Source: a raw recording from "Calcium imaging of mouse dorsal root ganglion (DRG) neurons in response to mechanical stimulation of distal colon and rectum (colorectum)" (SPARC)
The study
The authors image whole dorsal root ganglia (DRGs, T12 to S1) ex vivo, still connected to the colorectum. They apply distension, mucosal shear and then chemicals to the colorectum to characterise responding neurons and map them across ganglia.

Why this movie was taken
It is one of many recordings, not selected for its content. It shows the L5 DRG of a male mouse, 20 weeks, zymosan group; "Lyr2" probably means a second focal layer. VGLUT2 neurons express GCaMP6f (brighter when calcium rises); widefield. The file name indicates mucosal shear (fluid flow along the colorectal lining); onset times are not recorded. Only a small share of the neurons serve the colon. Top: fluorescence as deposited, reduced in size. Bottom: same field, aligned, rise over baseline relative to surroundings (black none, white 4%), lightly smoothed; field-wide changes are hidden, and movement, focus shifts or debris can light it up. Rings or crescents there during shifts are probably dust. 175 frames, about 35 s (timed from this mouse's other recordings); one frame in 12 kept, so brief events can be missed. Scale unknown.

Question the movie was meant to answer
Do any neurons in this ganglion change their calcium signal during the recording, and if so where and when?

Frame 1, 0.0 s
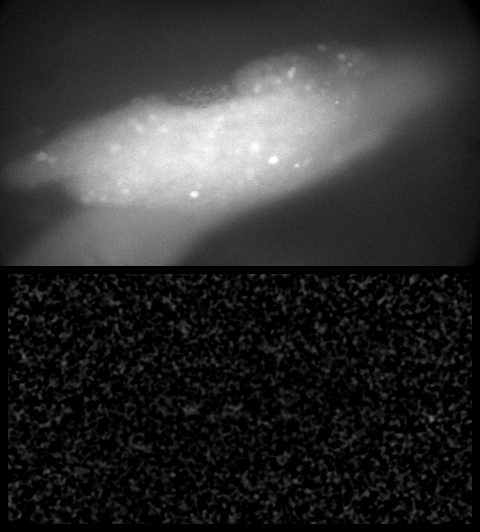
The L5 dorsal root ganglion holds the cell bodies of sensory neurons, each sending one axon branch to peripheral tissue and another to the spinal cord. Excitatory VGLUT2 neurons, which include most nociceptors, carry GCaMP6f here. When an afferent ending in the colorectal wall is deformed, mechanically gated channels depolarise it, and action potentials travel up the axon. Spikes that invade the soma open voltage-gated calcium channels, so GCaMP6f should brighten within a fraction of a second and fade more slowly as calcium is pumped out. The test is probably mucosal shear, which favours endings near the lining. Few responders, or none, would be expected: in earlier recordings of this kind only 7 of 791 colorectal neurons lay in L5, and all seven were high-threshold stretch cells rather than shear-sensitive ones [PMC6513768]. Zymosan in the colon makes mice hypersensitive to colorectal distension [PMC3477568], but one ganglion cannot show that effect.

At this moment the ganglion appears quiet. Discrete somata stand out along its margins and in the lobe on its upper edge, over a diffuse glow from deeper, out-of-focus cells and axons. A few very bright somata may have high resting calcium, strong expression or poor health; one frame cannot separate these. The rise-over-baseline map shows noise, with its brightest speck off the ganglion, and two faint traces in the middle that outline no cell body, so no neuron is demonstrably firing yet.

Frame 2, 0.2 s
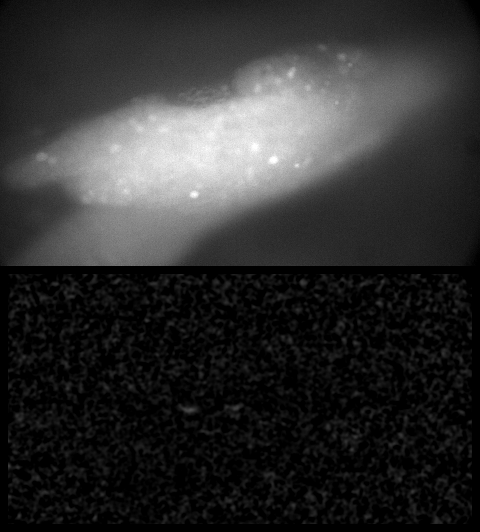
No L5 neuron shows a convincing calcium rise in this fifth of a second, although GCaMP6f is fast enough to have begun reporting a burst of spikes. The brightest somata and those in the upper lobe keep much the same fluorescence, so their brightness still reflects a steady state rather than firing.

The only structured signals are two short, flattened arcs side by side in the dense middle of the ganglion. A firing neuron should light up as a filled, rounded soma, but neither arc outlines a cell body visible there. Both were already faintly present at 0.0 s, and they sharpen together. That fits a slight tissue shift against fixed dust better than two neurons spiking at once, though blurred activity in deeper cells cannot be fully excluded. Whether shear has started is unknown, so this quiet does not yet show insensitivity.

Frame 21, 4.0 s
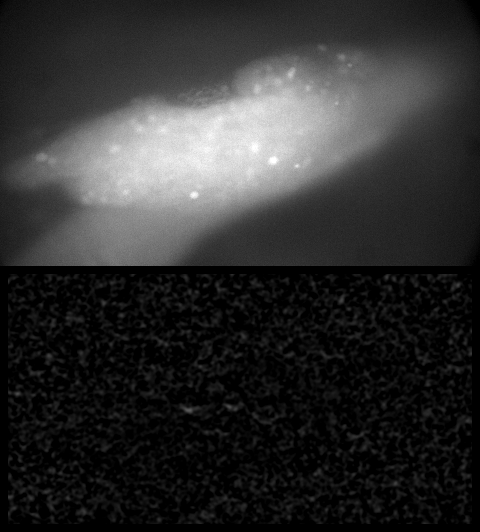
The L5 neurons stay quiet through these four seconds: no soma, whether among the brightest cells, along the margins or in the upper lobe, shows a rise in calcium that lasts beyond the flicker between neighbouring frames. In DRG somata, the calcium left by a burst of spikes typically takes a second or more to clear, so sustained firing of in-focus cells should have been caught. A single spike, or activity in deep cells blurred by the overlying glow, could still be missed.

The ganglion itself is creeping. Relative to fixed specks it slides slowly away from the lobed margin, by less than a tenth of a soma width in four seconds, and the two central arcs strengthen by roughly a fifth as it goes. They remain thin and never fill into cell bodies. Fainter arcs bowed the same way lie near the bright central somata, at the base of the lobe and on the lower margin. Slow strengthening in step with the slide, with no abrupt onset or decay, is what displaced tissue over dust gives and not a calcium transient. The creep could be bath drift or settling, and nothing yet dates the start of shear.

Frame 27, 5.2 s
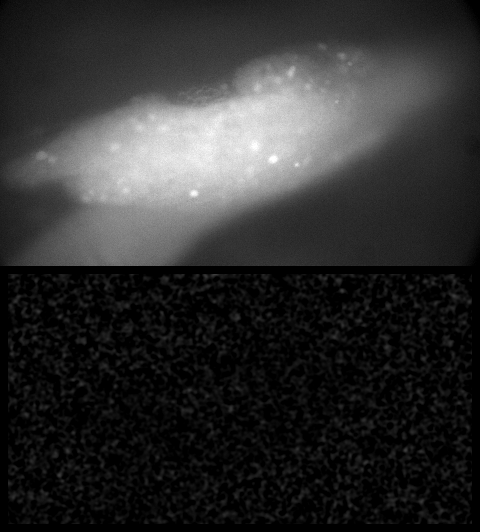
The L5 neurons remain at rest: through 5.2 s no cell body, among the brightest or in the upper lobe, brightens above the flicker, so no visible neuron has fired a sustained burst.

What changes abruptly is the ganglion's position. Between 4.8 and 5.2 s it jumps toward the margin that bears the lobe by about a fifth of a soma width, cancelling the slow creep before it. The paired arcs hold until about 4.8 s, then vanish together by 5.2 s. Two neurons clearing calcium would be expected to fade gradually and at their own rates, as pumps and mitochondria remove it. A simultaneous loss as the tissue moves strengthens the reading that the arcs were dust against displaced tissue.

The jump probably marks flow starting in the colon and tugging on the attached nerve. The other shear recording of this ganglion steps the same way at about 4.6 s, and its distension recordings move in repeated steps, as a pressure staircase would produce. Spontaneous colon contraction is less likely if the bath held nifedipine, as in earlier work with this preparation [PMC6513768]. The onset is inferred from movement, since the stimulus itself is not recorded.

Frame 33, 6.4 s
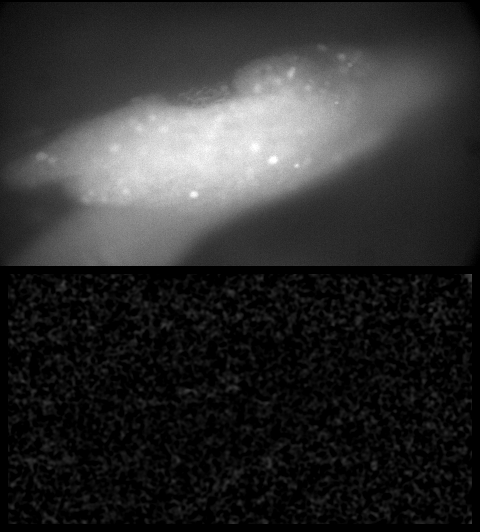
The L5 neurons are still at rest: no soma, whether among the brightest cells, along the margins or in the upper lobe, gains calcium beyond the flicker, so nothing here indicates a barrage of spikes arriving from the colorectum, even though flow has probably begun.

The ganglion keeps its new position and settles slightly further toward the lobed margin. The small backward shift of the somata within the picture is only the frame being re-aligned, because fixed specks move with it. Arcs re-emerge faintly from about 5.4 s, both by 6.0 to 6.2 s, now on the side nearer the lobed margin and bowed the opposite way. A fixed speck lights one edge or the other according to which way the tissue is displaced, so this change of side is what dust would produce. Two firing neurons would have stayed where they were. The absence of any return suggests a sustained pull on the ganglion rather than a tug and release.

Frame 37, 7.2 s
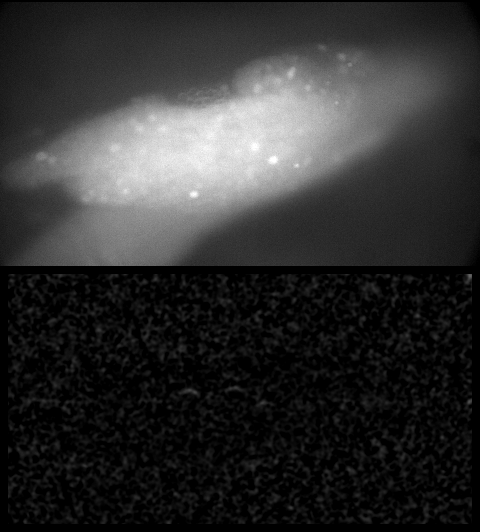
No L5 neuron gains calcium convincingly between 6.4 and 7.2 s. The brightest somata, the marginal cells and those in the upper lobe hold their fluorescence, so there is still no sign of spike bursts reaching visible cell bodies.

The ganglion has come to rest in its displaced position, with no further measurable travel. The paired arcs sharpen modestly as it settles, and by 7.2 s a fainter third one is clear, close to a bright central soma but beside it rather than filling it. All three are thin and bowed the same way. One displacement acting on several fixed specks would explain that shared shape, whereas neurons firing would brighten as separate rounded bodies.

A held displacement fits a steady pull, such as continuous flow through the colon would give. It also offers a test: a mucosal afferent excited by that flow should show a filled soma that rises and decays while the arcs stay constant.

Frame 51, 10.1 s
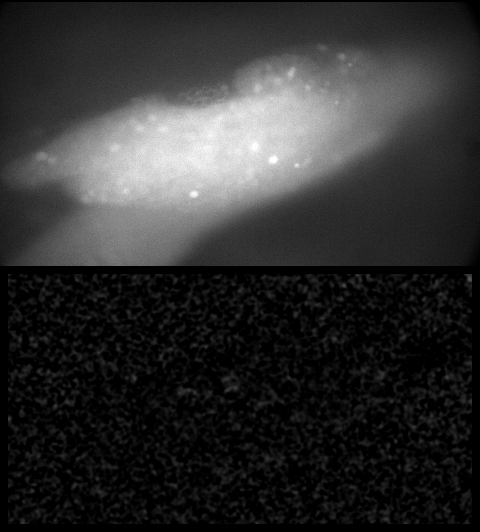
The L5 neurons remain at rest through 10.1 s: the brightest somata, the marginal cells and those in the upper lobe show no calcium rise that stands out from frame-to-frame flicker and lasts as a spike burst should.

The ganglion holds its displaced position to within a few hundredths of a soma width, so the probable pull on it is steady. The three arcs flicker with the noise but stay in place, still on the side nearer the lobed margin.

The one new event is not neural. From 9.7 s a blurred shadow crosses the tapering end beyond the lobe, probably nerve or root, with a brighter blurred patch beside it over the empty bath. Both are moving by 10.1 s. The tapering end loses about 1% of its light under the shadow. A signal that travels and extends beyond the tissue must come from something drifting through the bath above it, not from axons or somata losing calcium and not from the ganglion bending.

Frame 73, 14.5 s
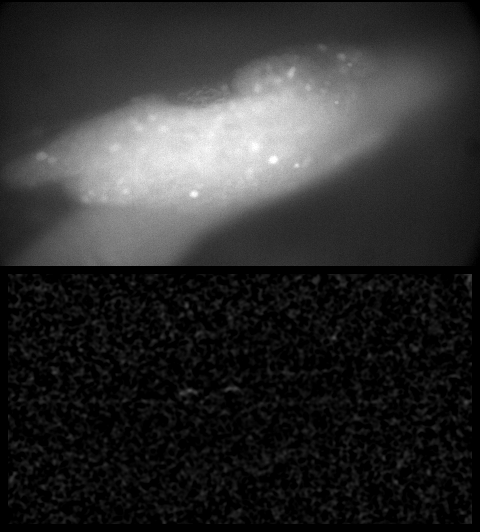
The L5 neurons remain quiet from 10.1 to 14.5 s. The brightest somata, the marginal cells and those in the upper lobe hold their fluorescence, and none shows the rise and slower decay expected when a spike burst loads a cell body with calcium. A faint speck near the far edge of the lobe at 14.5 s is no stronger than flicker and has no earlier build-up, so it counts as activity only if it persists.

The ganglion stays still in its displaced position, shifting by no more than a few hundredths of a soma width. The second arc's site carries two stacked traces, probably two overlapping specks, whose relative strength flickers with the noise; the third trace is weak but recurs throughout. Their steadiness over several seconds is unlike calcium, which pumps would have cleared. The drifting object has left the tapering end by 10.3 s and the field by 10.7 s, and the tissue beneath it returns at once to its earlier level. If flow has been on since about 5 s, roughly nine seconds of it have recruited no visible L5 cell.

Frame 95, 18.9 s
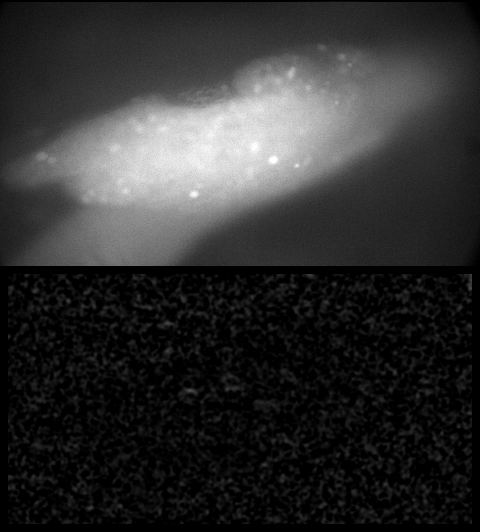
The L5 neurons show no calcium rise attributable to firing between 14.5 and 18.9 s. The brightest somata, the marginal cells and those in the upper lobe stay steady against the flicker. The speck near the far edge of the lobe is gone by 15.3 s, without the fading tail that calcium clearance from a soma would normally leave, so it was probably noise.

The ganglion keeps its displaced position and focus, with no measurable change in how sharply its somata or the meshwork stand out. The paired arcs stay on the side nearer the lobed margin, varying with the noise. The faint trace at the third site, between two bright somata and filling neither, is the same weak speck seen before and not a new signal. A steady position through these seconds fits a sustained pull on the ganglion. If that pull is shear flow, it continues without a visible neuronal response here.

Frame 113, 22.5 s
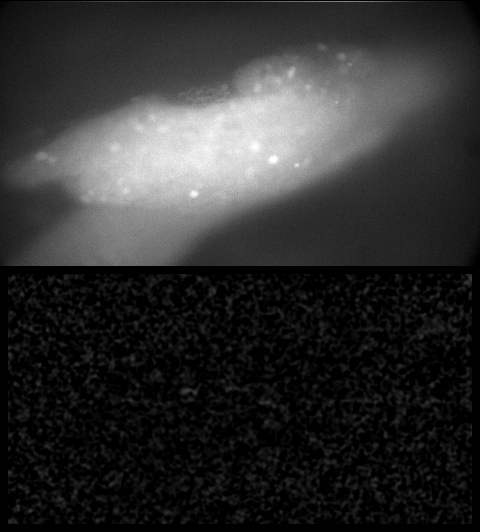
The L5 neurons still give no convincing calcium response between 18.9 and 22.5 s: the brightest somata, the marginal cells and those in the upper lobe hold steady against the flicker. A faint, irregular mottling close to one bright central soma at 22.5 s is barely above noise and has no earlier build-up; only persistence would make it a candidate.

The ganglion stays in its displaced position, creeping back from the lobed margin by only a hundredth or two of a soma width. The paired arcs dip slightly near 19.5 s and recover by 20.1 s without leaving their places, a change within the noise. The tapering end and the small somata at the lobe's far end show no measurable change, so there is no sign of tilt or refocusing. The neurons therefore stay silent while the mechanical state of the tissue is steady, which removes movement as a likely mask for a response in these seconds. The start of shear can still only be inferred.

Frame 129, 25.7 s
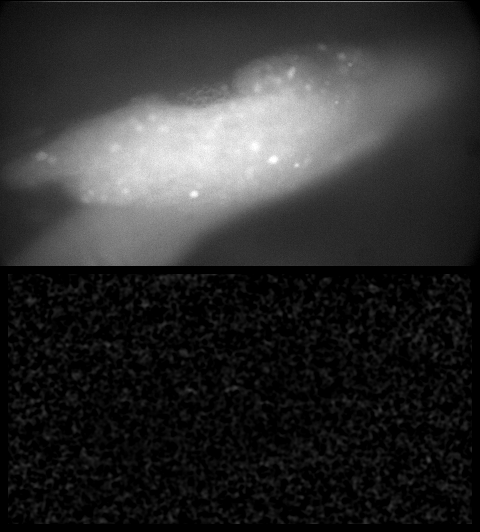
The L5 neurons remain at rest from 22.5 to 25.7 s: the brightest somata, the marginal cells and those in the upper lobe show no calcium rise that outlasts the flicker. The mottling beside one bright soma is gone by 23.1 s and does not rebuild, so it fails the persistence test.

The ganglion shows only slight residual movement, probably a slow creep back of a few hundredths of a soma width. The paired arcs stay on the side nearer the lobed margin and weaken by about a fifth, as a smaller offset from fixed specks would make them. Visible L5 cells have therefore given no sustained response in nearly 26 s, about 21 s of it since the jump near 5 s. If that jump was flow starting, shear has not visibly recruited them. This agrees with earlier recordings in which no L5 colorectal neuron was of a shear-sensitive class [PMC6513768], but without a dated onset it cannot be called insensitivity.

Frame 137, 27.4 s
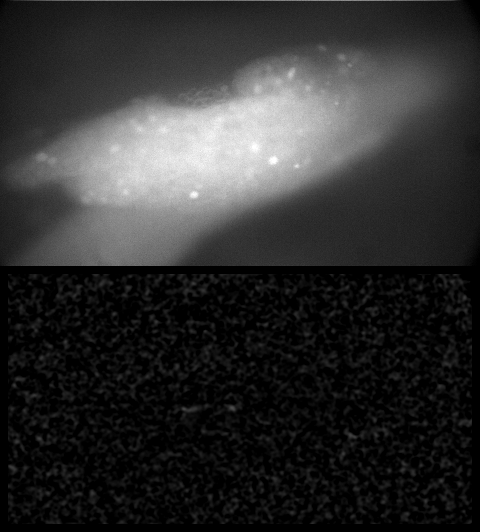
The L5 neurons remain at rest from 25.7 to 27.4 s: the brightest somata, the marginal cells and those in the upper lobe gain no calcium beyond the flicker.

The ganglion instead makes a second abrupt movement, reversing the first. From about 27.0 s it moves away from the lobed margin, by about a fifth of a soma width at 27.4 s. The paired arcs hold until about 26.6 s, fade by 27.2 s, then reappear together at 27.4 s, clearly farther from the lobed margin than before. Neuronal cell bodies keep their places in the aligned tissue, so calcium signals should not jump together. Fixed dust would light at its opposite edge when the tissue displacement reverses, making this strong evidence against two firing neurons. A mark on the lower margin also returns, where one lay before 5 s, so it is another speck and not a new response.

The two jumps are about 22 s apart. The other shear recording of this ganglion reverses at almost the same time, so this is probably flow stopping and the pull on the nerve being released.

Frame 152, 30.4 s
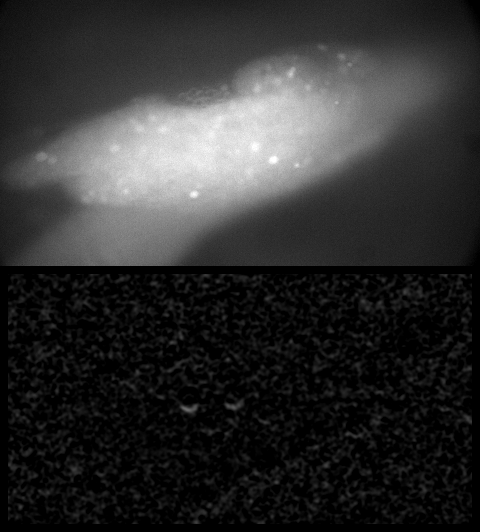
The L5 neurons still show no clear calcium response between 27.4 and 30.4 s: the brightest somata, the marginal cells and those in the upper lobe hold their fluorescence, so there is no sign of firing as the probable flow ends.

The ganglion travels a little further from the lobed margin and then holds, about a third of a soma width from where it sat between 6 and 25 s. That is slightly beyond its starting position. The paired arcs strengthen together by about 29 s on the far side. Weaker arcs return at the same time near the bright central somata, on the lower margin and beside small somata at the base of the lobe. The lobe-base trace is clearest at 29.8 s and fainter at 30.4 s. It is thin, bowed like the others, and lies where one lay during the first five seconds, so it is a speck revealed by displacement and not a neuron loading calcium. Part of the lower-margin signal follows the ganglion's edge, which the same shift would light.

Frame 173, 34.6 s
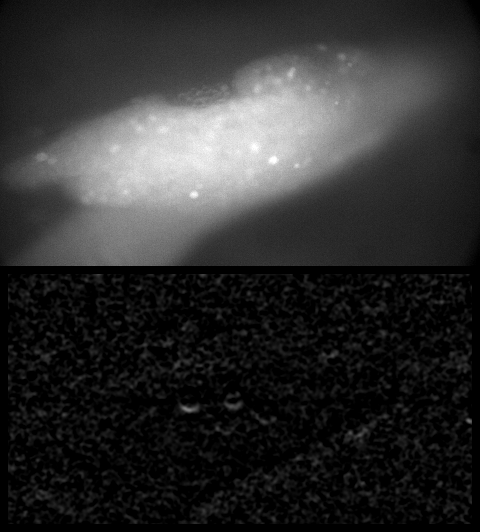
The L5 neurons give no convincing calcium response from 30.4 to 34.6 s: the brightest somata, the marginal cells and those in the upper lobe show no distinct rise and decay. The patch beside small somata at the lobe's base, faint at 31.8 s and clearer from 33.2 to 34.6 s, stays thin and irregular and strengthens with the central arcs, so it is a fixed speck rather than a weak response.

The ganglion stays displaced and creeps slightly further from the lobed margin. The paired arcs grow with it, the second nearly closing into a hollow ring, whereas a calcium-loaded soma should fill. The signal on the lower margin extends along the ganglion's edge by 34.6 s, supporting edge movement over a single neuron. Small somata at the lobe's far end soften by about 5% while the meshwork sharpens slightly, so the ganglion has probably also tilted or shifted in depth.

Visible L5 cells thus showed no clear sustained activity before, during or after the probable flow. Sparse colonic innervation at L5 could explain this, but the onset is inferred and brief or deep signals are easily missed, so it does not establish insensitivity.

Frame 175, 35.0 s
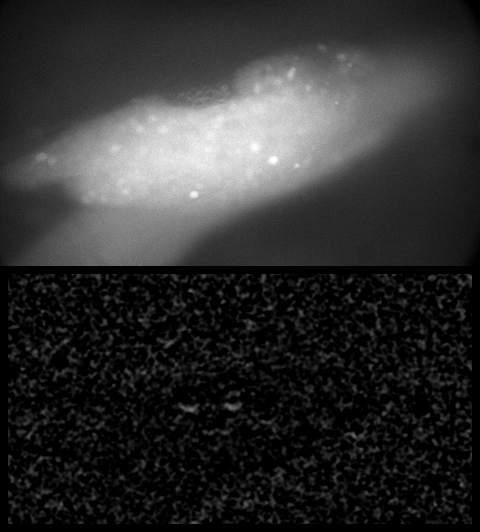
The L5 neurons stay quiet to 35.0 s: the brightest somata, the marginal cells and those in the upper lobe keep their fluorescence, so no visible cell body has loaded with calcium from a late spike burst.

The ganglion does not relax before the recording ends. It keeps the position it reached after 27 s, and the paired arcs remain as strong as in the preceding seconds. They look broken at 35.0 s because the grain is stronger in the final frame. The fainter arcs beside the central somata, at the lobe's base and along the lower margin are partly hidden by that grain rather than lost. Signals that persist unchanged for seven seconds while the tissue stays displaced behave like fixed specks; calcium in separate neurons would have fallen, each at its own rate.

The recording therefore closes with no identifiable response in this focal layer, and with no demonstrated insensitivity to shear.

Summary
Sensory neurons in the L5 ganglion send axon branches to peripheral tissue and the spinal cord. Spikes reaching a soma should open calcium channels and brighten GCaMP6f, which then fades as calcium is cleared. The brightest somata, marginal cells and upper lobe stayed steady from 0.0 to 35.0 s, with no convincing rise and decay.

The ganglion moved instead. It crept away from the lobed margin until 4.8 s, jumped toward it by about a fifth of a soma width by 5.2 s, and held there for some 22 s. It jumped back from about 27.0 s, slightly past its starting position, and stayed there to the end. The paired central arcs changed side at both jumps, as fixed dust would. Weaker arcs at the lobe's base and lower margin appeared only before 5 s and after 27 s, so they follow the same movement. A shadow over the tapering end at 9.7 to 10.1 s came from something drifting through the bath.

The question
No L5 neuron showed an identifiable calcium change, so I can name no responder, place or onset. Among about 200 soma-like spots, none rose locally by more than about 1.2% in a form resembling a calcium transient, and a 2% rise fading over two seconds would almost always have been found. In the other shear recording of this ganglion, at another focal layer, one soma does brighten at about 2.4 s, before that recording's jump, and takes some 20 s to fade. Real responses can therefore be seen in this ganglion, and that cell's site stays flat here. The patch at the lobe's base, 31.8 to 34.6 s, is dust. Single spikes, brief bursts between kept frames, deep cells and field-wide changes could still be missed. The two jumps probably mark flow starting and stopping, but the stimulus is not recorded, so silence does not establish insensitivity. Few responders were expected: earlier work found only 7 of 791 colorectal neurons in L5, none shear-sensitive [PMC6513768].

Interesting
1. A few somata stay much brighter than their neighbours throughout. They could have strong expression, high resting calcium or damage. The steadiness is clear, but its cause is unknown. A calcium-insensitive co-label, ratiometric calcium imaging and a viability dye would help separate these; a depolarising potassium pulse would test whether they still respond.

2. No clear spontaneous firing appears, although this mouse is in the zymosan group. Colonic zymosan makes mice hypersensitive to distension [PMC3477568]; here, few L5 cells may serve the colon, or sensitisation may need a stimulus to appear. Confidence is low from 35 s of one focal layer. Retrograde colon labelling, longer full-rate recordings and control ganglia would test this.

3. The ganglion's two jumps, about 22 s apart, recur at nearly the same times in the other shear recording, and its distension recordings move in steps instead. Colonic filling or flow probably tugs the ganglion through its attached nerve, so tissue movement may serve as a stimulus clock. The jumps are certain, their driver only likely. Recording pump state and colon pressure alongside the ganglion, then clamping the nerve, would test it.

